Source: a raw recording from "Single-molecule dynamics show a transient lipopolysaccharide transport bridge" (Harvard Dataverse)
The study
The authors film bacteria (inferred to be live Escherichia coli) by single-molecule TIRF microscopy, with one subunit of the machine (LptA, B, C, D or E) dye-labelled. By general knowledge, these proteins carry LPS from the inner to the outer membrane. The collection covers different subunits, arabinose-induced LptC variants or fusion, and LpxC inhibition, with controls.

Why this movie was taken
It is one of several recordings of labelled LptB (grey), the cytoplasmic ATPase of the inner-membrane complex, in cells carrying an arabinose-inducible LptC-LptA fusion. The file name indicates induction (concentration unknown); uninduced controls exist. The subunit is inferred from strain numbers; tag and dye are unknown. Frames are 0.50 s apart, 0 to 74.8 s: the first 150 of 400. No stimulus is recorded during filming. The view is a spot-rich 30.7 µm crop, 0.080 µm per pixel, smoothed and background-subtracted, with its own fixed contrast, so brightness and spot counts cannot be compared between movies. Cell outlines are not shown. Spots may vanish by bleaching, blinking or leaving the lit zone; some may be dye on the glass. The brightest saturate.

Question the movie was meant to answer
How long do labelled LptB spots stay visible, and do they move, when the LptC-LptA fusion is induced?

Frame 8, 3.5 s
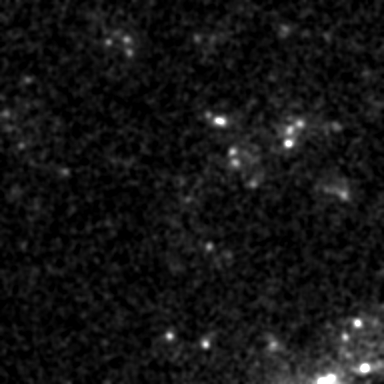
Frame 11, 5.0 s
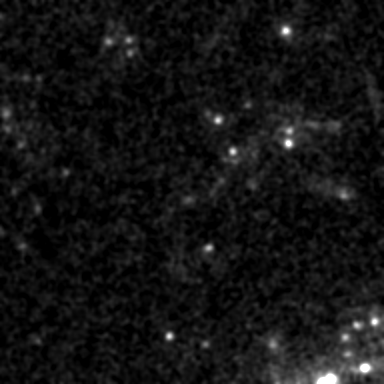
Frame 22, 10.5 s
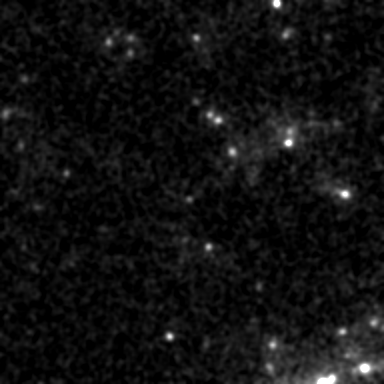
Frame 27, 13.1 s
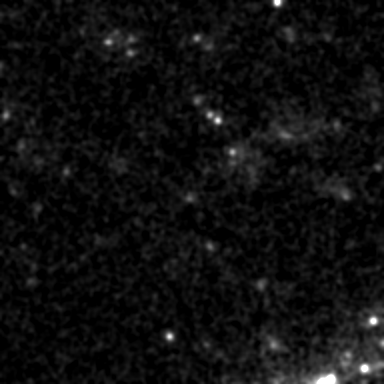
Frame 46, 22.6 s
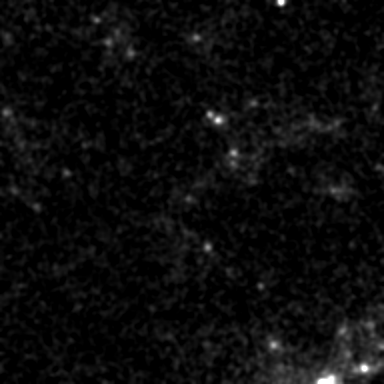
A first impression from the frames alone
One membrane point captures LptB repeatedly for the whole movie. Seen: a focus forms within about 0.5 µm of the same point at 2.0 to 4.0 s, 21.1 s, 25.6 s, 29.6 s, 57.2 to 60.7 s and 68.3 to 70.3 s, with haze between visits. The notes treat the 2 to 4 s flicker beside the pair and the late stops at the band's end as separate sites, but they appear to be the same place. Established: a bridge to an immobile outer-membrane partner would hold the inner-membrane complex. Inference: a durable docking point, such as LptD-LptE or a pole, outlives each LptB visit and captures successive molecules. Visits of about 1 to 3 s recurring over about 70 s fit reuse of a site better than one long hold. A single blinking dye is less likely because the focus shifts by a few tenths of a micrometre between and within visits, but it is not excluded.

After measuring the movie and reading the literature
LptB pauses repeatedly at one cell's end
In one bacterium, labelled LptB brightens and stops again and again within half a micrometre of one cell end, but not at a single fixed point, and stops of this kind are not generally concentrated at cell ends.

LptB powers the export of lipopolysaccharide from the inner membrane. The first reader suggested that one membrane point captures it repeatedly. The tests of a special point came out against it, so I put them first.

The visits do not share a centre: fits cover about 0.5 x 0.4 µm, with variance between visits 12 times that within them (p = 0.0002), while the field shifts by at most 27 nm. Nor is the revisit count remarkable for its surroundings: a looser detector gives 14 episodes at the site, in the top 1% of 535 haze points but chosen in hindsight, against 7-13 at other points on the same rod. And cell ends are not favoured in general. In 21 automatically chosen induced rods, 12 multi-frame stops were at ends and 28 mid-rod, just the share expected from length; in 10 uninduced rods, 12 and 25. My earlier hand-picked tally of 22 to 4 was biased by choosing rods with visible end spots, and I withdraw it. The automatic set does not include the main rod itself.

What is seen is narrower. The site is the free end of one rod about 3 µm long. Foci form there in about 13 episodes from 2.0 to 70.3 s. All 5 multi-frame strict events in that rod are at that end, though 5 of its 14 strict events of any length are mid-rod. Occupied time is 48-66 frames at the end against 13-29 elsewhere along the rod. The best visit, frames 138-141, is as narrow as an immobile spot for about 2 s; several dim visits are smeared. One rod in another induced movie shows a similar run of about five stops.

The cause is untested. Most likely LptB slows or stops at many places, and this end simply held more signal in this 75 s excerpt. One or two blinking, slow molecules are the main rival: stops at frames 135-141 are neighbours, and dimmer foci later lie further up the rod. Simulated free diffusion on a level rod gives no end excess, but a tilted cell was not modelled. Smoothing and contrast cannot make the spots, although they affect which dim ones are counted.

The nearest opened paper reports confined motion of TonB and FepA. Others find scattered LptD islands and no new LPS at old poles, neither of which suggests a polar dock. The source paper could not be opened. What remains is one cell, with one similar rod: of low interest until two-colour LptB and LptD imaging is done.

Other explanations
1. One or two slow molecules, or a small cluster, confined to this cell end and blinking or moving out of focus: about 25%. For: occupied time is concentrated there; frames 135-137 and 138-141 are adjacent in time and about 0.2 µm apart; dimmer foci then appear further up the rod in frames 142-149. Against: long gaps with only haze. Not separable in one colour at 0.5 s.
2. Several long-lived binding sites within this cap that hold successive LptB: about 10%. For: narrow, still spots in the best visits. Against: no end preference across 31 automatic rods; no LptD data.
3. Geometry, a tilted cell or slow diffusion seen at a curved end: about 10%. For: dim visits are smeared and haze rises slightly near the end (29 to 35). Against: simulated free diffusion on a level rod gives an end share of 22-31%, no excess per length; tilt was not simulated.
4. One durable docking point: about 2%; one blinking dye: about 1%. Both conflict with the spread.
5. Dye on glass, drift, noise: about 2%.

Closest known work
Nearest opened: PMC5147803, single-molecule confined motion of TonB (0.27 µm radius) and FepA in E. coli, with apparent clustering. Same: an inner-membrane protein lingering in a region a fraction of a micrometre wide. Different: protein; no repeated stops at a cell end in the passages read.
PMC11912417 (opened): LPS and outer-membrane proteins immobile; LptD in randomly distributed islands; LPS insertion slow at poles. No LptB dynamics.
PMC11898776 (opened): new LPS enters the cylinder and septum, not old poles; speaks against reading end stops as productive transport. Tracks LPS, not LptB.
PMC4280142 (abstract only): dynamic polar preference of DcuS. 
PMC10842706 (source, not openable): by title, a transient LPS bridge.
Left as new: only that LptB lingered repeatedly at one end in one cell, with one similar rod.

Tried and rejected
General polar preference: rejected by automatic rods, after hand-picked rods had suggested it. In the hand-picked rods all strict events were 51 end to 51 mid (induced) and 10 to 83 (5 uninduced, crowded). Single fixed centre, two-level blinking and drift, free diffusion on a level rod (it did not give an end excess). Unusual revisit count: weak, in the top 1% but chosen in hindsight and close to its own rod. Not runnable: raw intensities, all 400 frames, two-colour imaging, cell outlines, reading the source paper.
Processing: the movie is a spot-rich crop, smoothed, with subtracted background, fixed contrast and no bleach correction. This cannot create the localised bright spots, but contrast and bleaching make late spots easier to detect, the first 75 s of 200 s sets the visit count, and 2D projection compresses the curved end. Averaging was used only to locate rods.

